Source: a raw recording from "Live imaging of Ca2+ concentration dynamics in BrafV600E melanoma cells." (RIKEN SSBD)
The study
The authors ask what triggers Ca2+ transients in mouse tumour cells, used as a proxy for prostaglandin E2 secretion. The collection includes intravital two-photon calcium imaging, wide-field recordings of cultured cells, and whole-mouse bioluminescence of promoter reporters in tumours.

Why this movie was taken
It is one of the bioluminescence recordings, here with Akaluc luciferase driven by the constitutive CAG promoter, probably as a reference for other reporters (not stated). Anaesthetised mice, in two rows of six, bear subcutaneous BrafV600E melanomas listed as parental, Ptgs1/Ptgs2 (COX-1/COX-2) double-knockout and Gnaq-knockout, day 4 after implantation by file name. Which tumour is which is not recorded. AkaLumine was injected intraperitoneally before imaging, delay unknown, so light depends on substrate delivery and clearance as well as reporter amount. Left: reflected light, grey. Right: bioluminescence of the same field, black through red and yellow to white. 22 frames, 70 s apart, 0 to 24.5 min; pixel size unknown; fixed contrast per panel. Cells are not resolved. Specks are camera noise; the brightest spots saturate, and black notches to their right are artefacts.

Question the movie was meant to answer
How much light does each tumour emit with a constitutive reporter, and does it change during the recording?

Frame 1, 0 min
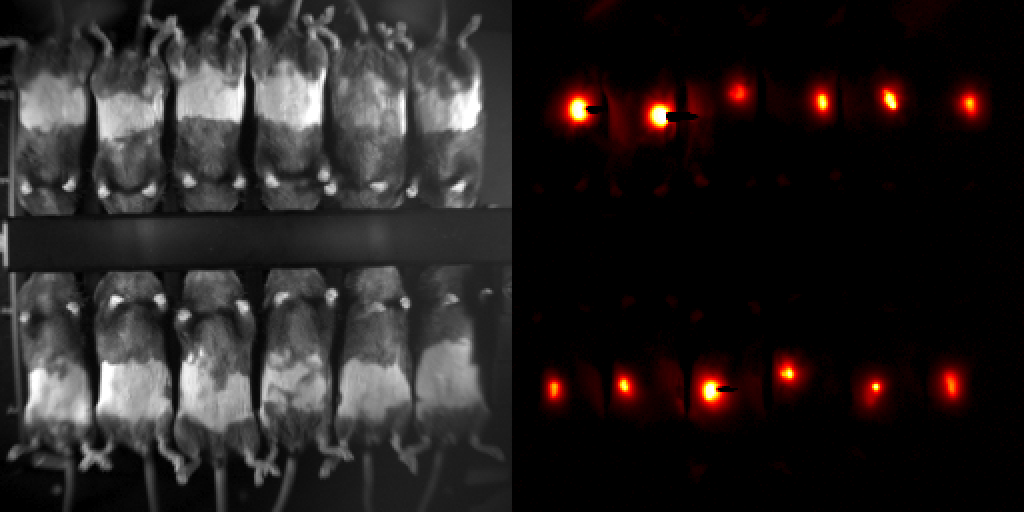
Each mouse carries a young subcutaneous graft of BrafV600E melanoma cells that make Akaluc from the always-on CAG promoter. Akaluc oxidises AkaLumine using ATP and oxygen and emits far-red to near-infrared light, which crosses skin and blood relatively well. The substrate must first pass from the peritoneum into blood and then into the tumour, so output reflects living reporter cells, expression per cell, perfusion, oxygen and depth together.

In other work, oncogenic BRAF signalling can raise COX-2 and prostaglandin E2, while Gq, encoded by Gnaq, links receptors through phospholipase C to Ca2+ release. This reporter reads neither pathway directly; it probably offers a baseline for viable tumour mass and substrate supply.

All twelve grafts are already emitting, one focus within or near each shaved area of the back, so substrate has reached every tumour and viable cells persist at day 4. Output is uneven: two neighbours in one row and one mouse in the other saturate, while the third mouse of the first row is dimmest. Soft halos mostly reflect scattering in tissue, so they overstate tumour size; elongated foci in some mice may mean grafts spread along the injection track. Genotype cannot be assigned, and one frame cannot show whether substrate is still rising, steady or clearing.

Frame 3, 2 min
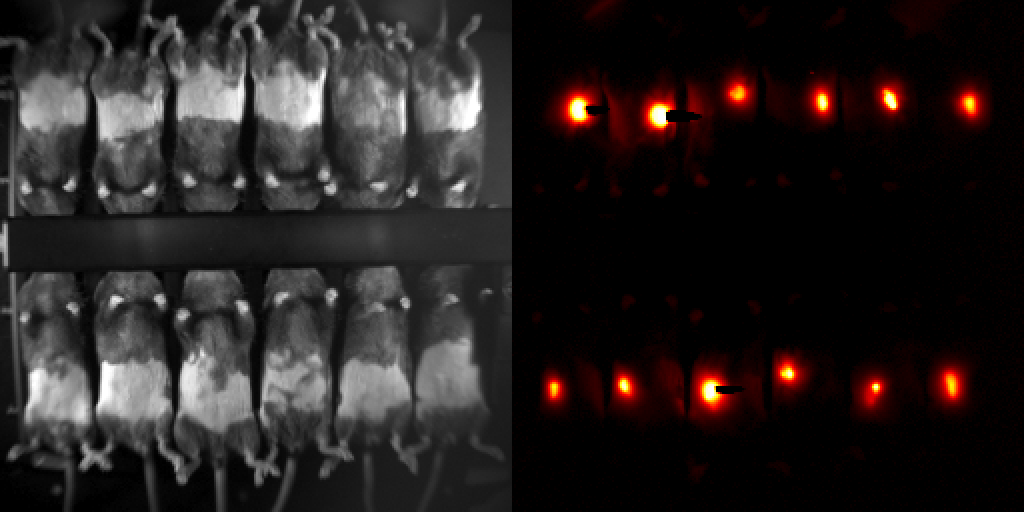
AkaLumine is still accumulating in every mouse, since all twelve grafts brighten over these two minutes. The third graft of the first row, the dimmest at the start, roughly doubles in two successive steps while its focus stays in place. The last mouse of the other row gains about three quarters and the last of the first row about half; most others gain 20 to 45%. The cores of the three saturated tumours are clipped, but the unclipped scattered light around them strengthens too, by roughly 15 to 45%, so they are probably rising as well. The differences between mice narrow slightly.

Cell division or new Akaluc synthesis from the CAG promoter would add little in two minutes, so the enzyme pool is effectively fixed and substrate supply is the likelier variable. The third graft may be receiving substrate later, through slower peritoneal uptake or poorer perfusion, rather than simply holding fewer cells. A change in oxygen or blood flow under anaesthesia could also contribute. Its low initial output was therefore not a reliable measure of tumour mass.

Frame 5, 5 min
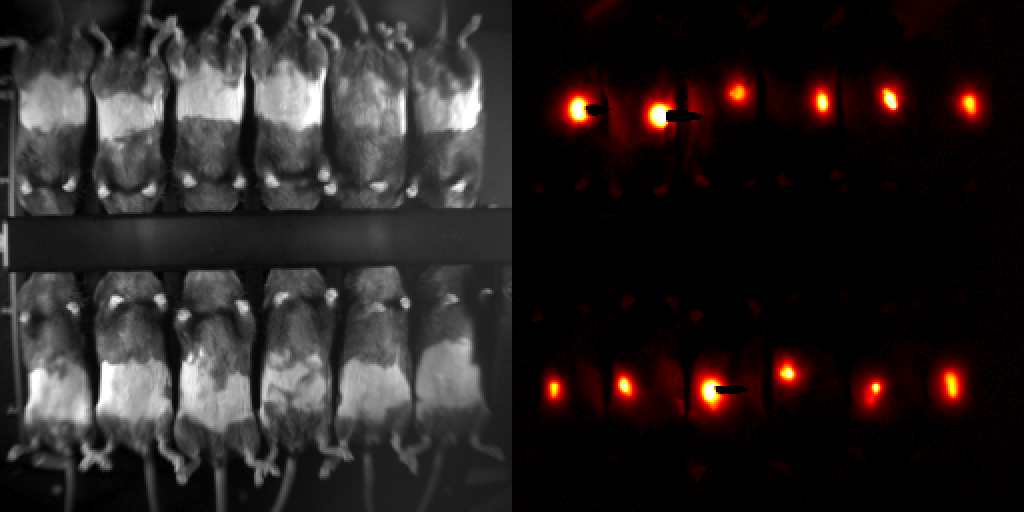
Substrate is still building up in most tumours, because nearly all grafts go on brightening, only more slowly than in the first two minutes. The second, fifth and last grafts of the other row each gain about a quarter, and the other unsaturated grafts of both rows roughly 10 to 15%. The scattered light around the three saturated tumours also strengthens a little, least around the first row's first graft.

The third mouse of the first row is the exception. Its stepwise rise pauses, and its graft still has the weakest peak. A brief fall in its local perfusion, or a slight change in body position, could interrupt the gain without any loss of cells.

The slowing is what is expected as AkaLumine delivery comes closer to its loss through clearance and oxidation by Akaluc, or as the enzyme nears saturation. The mice are evidently at different stages of that approach, so the differences in light between them still mix substrate kinetics with viable cell number, expression per cell and depth.

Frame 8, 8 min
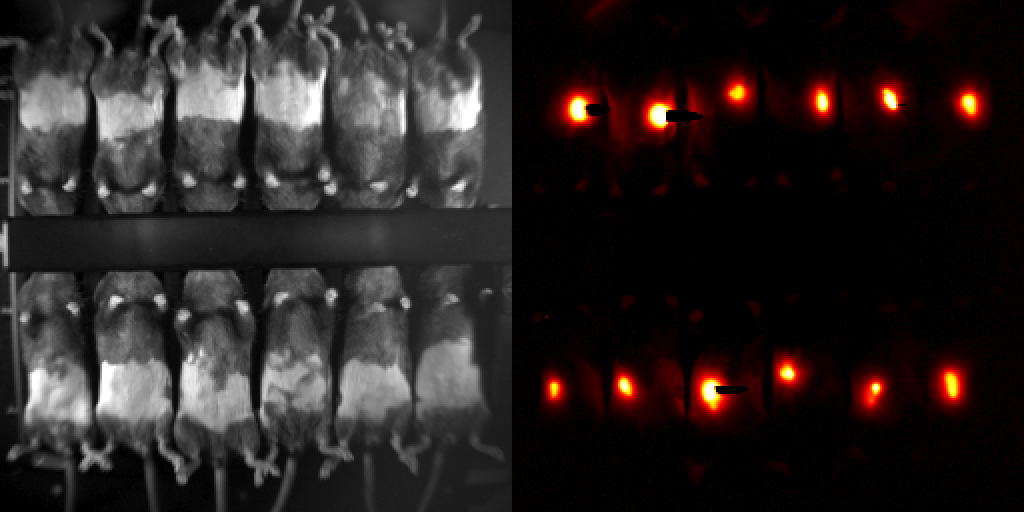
Most grafts keep gaining light, so AkaLumine delivery still exceeds its loss in those tumours. The last mouse of the first row gains most, by about half, and the fourth gains about a fifth. In the other row the fifth and last grafts each rise by about a quarter, and the second and fourth by about an eighth. The fifth graft of the first row now exceeds what the camera can record at its core, since a dark notch appears beside its focus, so its peak is underestimated.

The third graft of the first row jumps by 6 min and has lost about a quarter of that level by 8 min, though it ends brighter than at 5 min. No other graft falls with it, so the drop belongs to that mouse; breathing position or a brief change in perfusion is more likely than a camera change.

The first graft of the other row has nearly stopped rising. The rises occur in fixed places over minutes, which fits substrate build-up better than growth or new Akaluc synthesis; better oxygenation or blood flow is an alternative. Mice approach their maxima at different times, so comparing tumours at one moment partly compares substrate kinetics.

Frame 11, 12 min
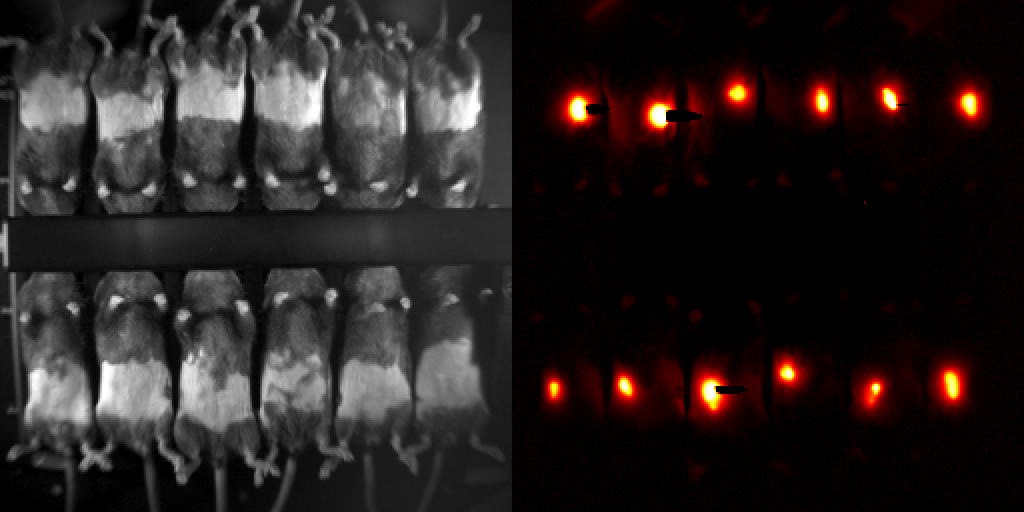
The tumours now part company: some are still filling with substrate while others have reached their maximum. The last graft of the other row climbs steadily by about 30%, the largest smooth gain of this interval, so AkaLumine is probably still arriving there well ahead of its loss. The last graft of the first row dips at 9 to 10 min and then recovers to a clearly higher level at 12 min.

The three most strongly saturated tumours, and the first and fourth grafts of the other row, hardly change. There delivery and loss are probably about balanced, or Akaluc is close to its ceiling. The first graft of the other row is never clipped, so its levelling is real.

The third graft of the first row and the fifth of the other row brighten by 10 min and fall back by 12 min, the third still ending higher than at 8 min. Such losses within about a minute point to breathing position or local perfusion rather than cell number. No graft shows a sustained decline, so there is no sign of widespread loss of oxygen, ATP or viable cells. The ranking of the unsaturated tumours is shifting, which shows that it partly reflects substrate kinetics.

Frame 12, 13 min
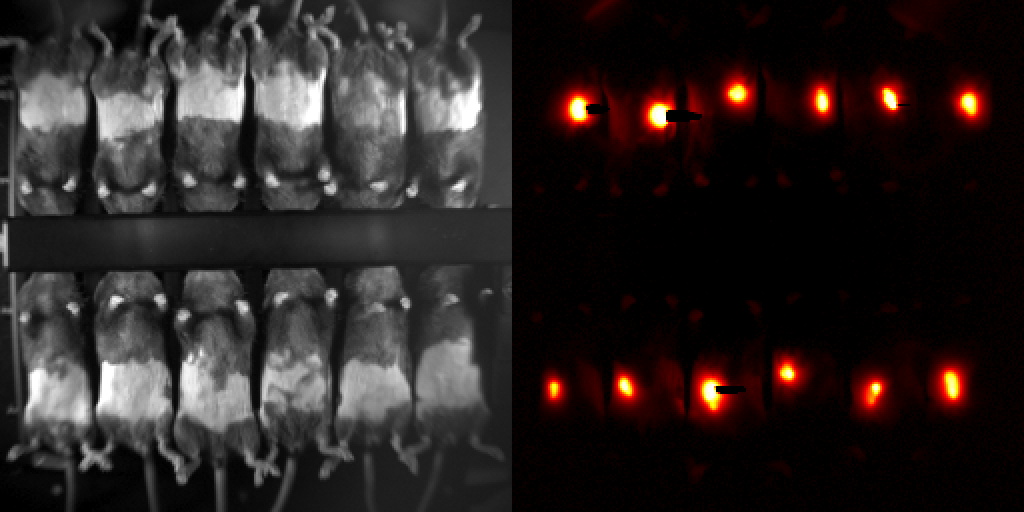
AkaLumine is still gaining on its loss in the last graft of the other row, which brightens by a further 8% or so in this minute, in line with its steady climb. The other smoothly behaving grafts change by only 1 or 2%, so supply to their tumour cells is probably close to balancing clearance and oxidation by Akaluc, or the enzyme is near its ceiling.

The third graft of the first row and the fifth of the other row jump by about a quarter to a third. Both had dropped in the minute before, so most of this is recovery from a dip, although each ends at or slightly above its previous best. The last graft of the first row gains almost nothing.

The mice keep their posture, and no focus moves or fades, which argues against a sharp fall in tumour perfusion, oxygen or ATP under anaesthesia. In the saturated tumours the core is clipped, and one minute is too short to tell a plateau from the start of a decline.

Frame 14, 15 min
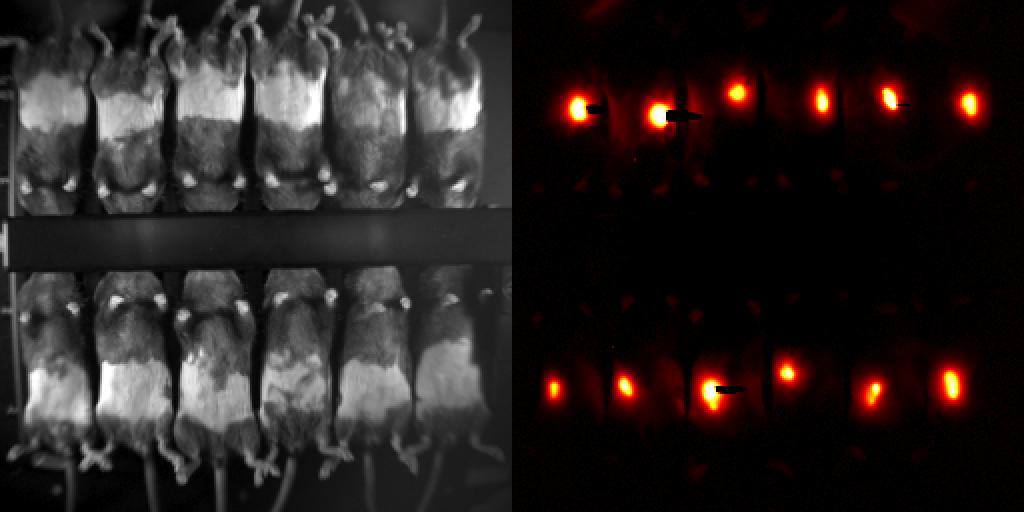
The last graft of the other row keeps gaining, by about 10%, and now shines more than four times as strongly as at the start, so substrate is probably still accumulating in its cells. The fifth graft of that row holds most of its recent gain. The third graft of the first row falls by about a fifth, another short reversal. Scattered light around the first row's second graft and the other row's third weakens by about 4 to 5%, a first hint that clearance is overtaking supply there. Most other grafts are nearly level.

Faint light also comes from the ears and paws, the pale, sparsely haired parts. It is not constant: beside the first two mice of the first row it rose by about 60% while those tumours brightened and is now slipping slightly with them. It therefore probably is scattered or reflected tumour light, although weak emission from the substrate itself could follow a similar course. It is not good evidence of tumour cells that have spread there.

Even with a constitutive promoter, then, substrate kinetics still change the light of some tumours severalfold, so one exposure does not give reporter amount.

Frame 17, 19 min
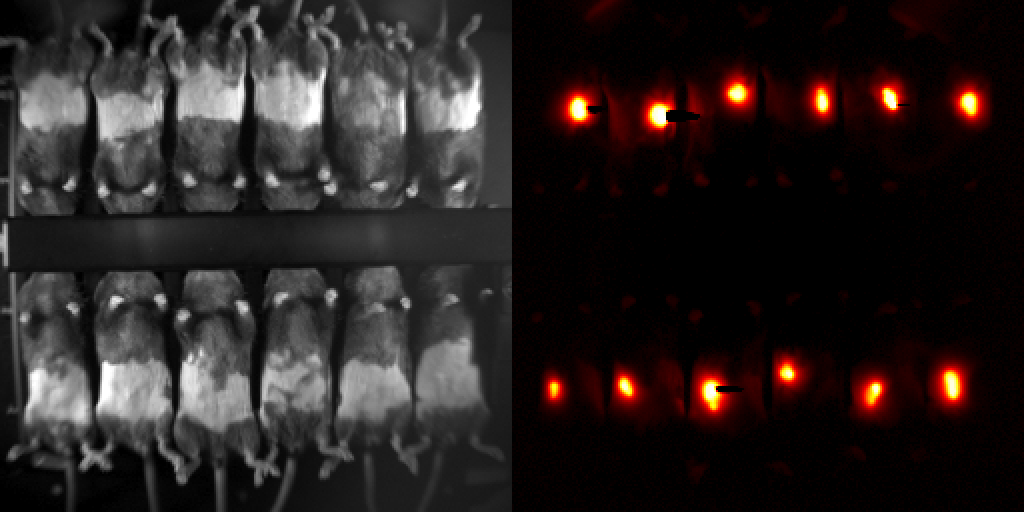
Substrate is now waning in some tumours while others still gain. The scattered light around the first row's first and second grafts and the other row's third, which is not clipped, falls by about 7 to 11%, and the saturation notch beside the other row's third graft thins with it. There clearance and oxidation probably now exceed AkaLumine delivery; falling oxygen or blood flow could also contribute.

The last graft of the other row still climbs, by about 13%, and the last of the first row by a similar amount, so those mice are at an earlier stage of the same course. The third graft of the first row rises by about 40% from its 15 min dip to its brightest level so far. The fifth graft of the other row dips at 16 min and recovers by 18 min, more like breathing or a brief perfusion change than a loss of cells, and ends about a fifth higher.

The first and fourth grafts of the other row stay nearly level. All twelve tumours still emit strongly, so the Akaluc-expressing cells keep enough ATP and oxygen to sustain the reaction.

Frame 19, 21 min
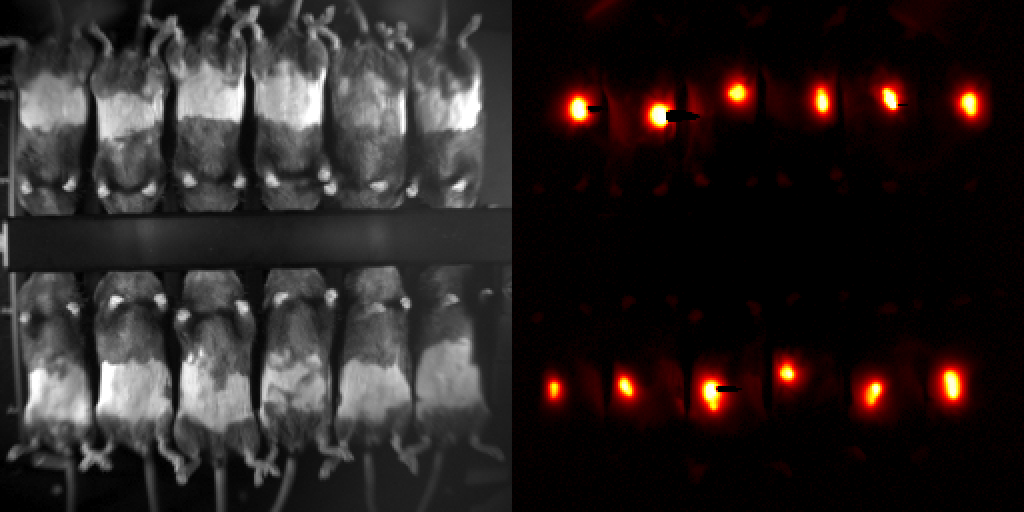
Clearance is now overtaking supply in more of the tumours. The first, second and fourth grafts of the other row lose about 4 to 5%, and the first of these is never clipped, so its fall is directly visible. Scattered light around the three strongly saturated tumours weakens by a further 4 to 7%, and the notches beside the first row's first graft and the other row's third shrink a little.

The last graft of the other row still gains about 6%, more slowly than before, so its cells are probably nearing their own maximum. The fifth graft of that row is briefly at its brightest so far at 20 min and then falls back. The third graft of the first row loses about a quarter from its 19 min level, another of its short reversals.

Posture is unchanged, and the slow declines run alongside continued gains in neighbours under the same camera. A general fall in detection or in anaesthetic depth is therefore less likely than separate substrate time courses in separate mice.

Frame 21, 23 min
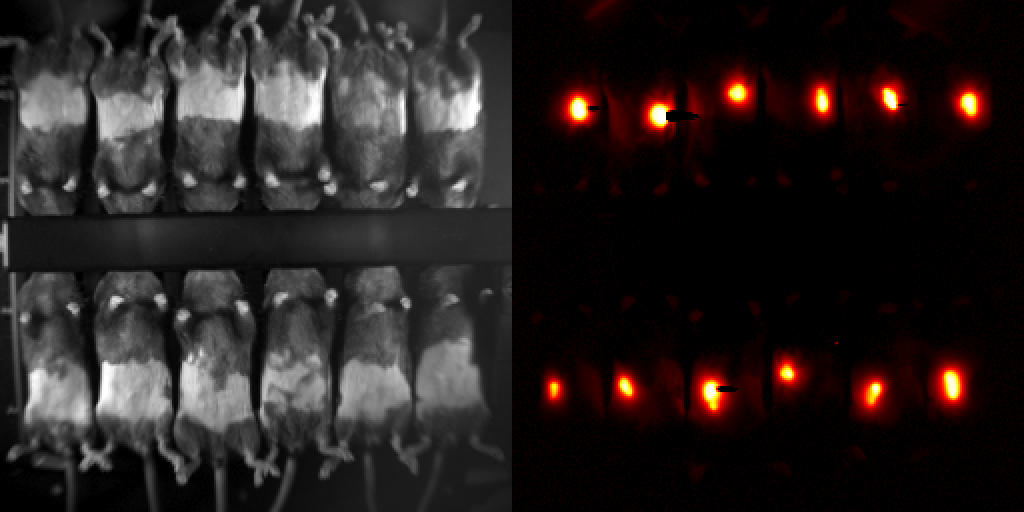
The slow loss of light continues in several tumours, probably as AkaLumine is cleared faster than it arrives. The first and fourth grafts of the other row lose another 5 to 7%, the scattered light around the three strongly saturated tumours another 5 to 6%, and the notches beside the first row's first graft and the other row's third shrink again. The last graft of the other row gains only about 3%, so it is close to its maximum. The fifth graft of that row dims at 22 min and largely recovers by 23 min, repeating its short reversals, while the third of the first row regains part of what it lost.

In other work, AkaLumine saturates luciferase at low concentrations; cultured cells with Akaluc plateaued at about 20 µM (PMC8803776). An enzyme ceiling could thus help flatten the maxima, with output then set mainly by active enzyme, ATP and oxygen. It does not easily explain grafts that are now falling, unless oxygen or ATP is dropping, so substrate is more likely limiting there. This movie does not measure substrate and cannot separate the possibilities in the grafts that stay level.

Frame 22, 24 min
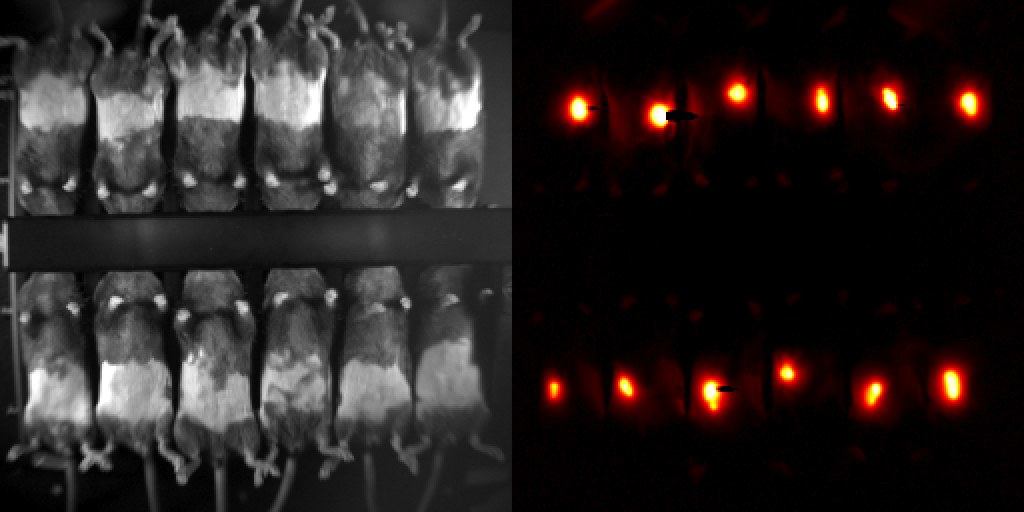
The recording ends with the tumours at different points of their substrate course. The last graft of the other row has levelled off. The notches beside the first row's first and fifth grafts and the other row's third are thinner, and the scattered light around the first and third of these weakens again, continuing declines of many minutes. Clearance has therefore probably begun there. The fifth graft of the other row rebounds by about a tenth.

Over the whole movie all twelve tumours brighten at first, most probably from substrate build-up. The last graft of the other row gains most, more than fivefold and almost without a pause; the third of the first row gains about as much, with repeated reversals. The three strongly saturated grafts and the first, second and fourth of the other row crest at about 7 to 14 min and then fall slowly. The first graft of the other row is dim throughout although it crests early, so late substrate does not explain it; fewer viable cells, lower expression, greater depth or poorer perfusion could. Without tumour identities, none of these differences can be assigned to COX or Gnaq loss.

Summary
BrafV600E melanoma cells in each graft make Akaluc from the CAG promoter, and Akaluc oxidises AkaLumine, using ATP and oxygen, to emit light through the skin. All twelve grafts emit at 0 min, so each holds viable cells already supplied with substrate.

All twelve brighten at first, probably as substrate builds up. The other row's last graft climbs almost without a pause, more than fivefold by 23 min, then levels. The first row's third graft, dimmest at the start, ends about five times brighter but with repeated drops of a fifth to a quarter. The first row's last and the other row's fifth grafts gain between three- and fourfold. These are minimum gains wherever cores clip.

The three strongly saturated grafts (first row's first and second, other row's third) crest at about 7 to 11 min, and their unclipped surrounding light then falls by about 25 to 30%. The other row's first graft, never clipped, falls about 13% from its 9 min crest; its second and fourth decline more slightly. In these tumours, clearance and oxidation probably overtake supply.

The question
The movie answers partly. Every tumour emits from one fixed site, but only relative amounts can be read, because there is no calibrated scale and most cores clip at some time. The first row's first and second grafts and the other row's third stay among the brightest, and the other row's first is the weakest by the end.

Output does change, over the first ten minutes in all tumours and throughout in some. The ranking shifts: the other row's last graft starts among the dimmer ones and its displayed light ends level with the saturated tumours, whose true output is hidden. A CAG reference is therefore usable only with whole time courses or matched timing. Genotype effects cannot be judged.

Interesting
1. Tumours crest at different times, from about 7 min to the end. The brightest crest early, but so does the dim first graft of the other row, so depletion of substrate by large grafts cannot be the whole explanation. Peritoneal uptake and perfusion probably differ between mice; in other subcutaneous tumours the peak came sooner as days passed after implantation, presumably as vessels formed (PMC2910476, with D-luciferin). I am confident of the rises and of the declines, less of their cause. Unsaturated exposures from injection onward, with intravenous dosing and a perfusion dye, would test this.

2. The other row's fifth graft has two parts. A dim tailward limb, already present at 0 min, brightens about eightfold, while the unclipped flank of the compact core only doubles, so the focus becomes an oblique streak. A poorly perfused part of the graft may receive substrate later; growth is too slow to explain it. The unequal brightening is clear, its cause a guess. Tomographic bioluminescence, then histology of vessels and Akaluc, could tell.

3. Ears and paws carry faint light that rises and falls much as nearby tumours do. Scattered or reflected tumour light is the likeliest source, and spread tumour cells the least likely, though emission from the substrate itself could follow a similar course. Tumour-free mice given AkaLumine, shielding of the grafts, and ex vivo imaging would separate them.

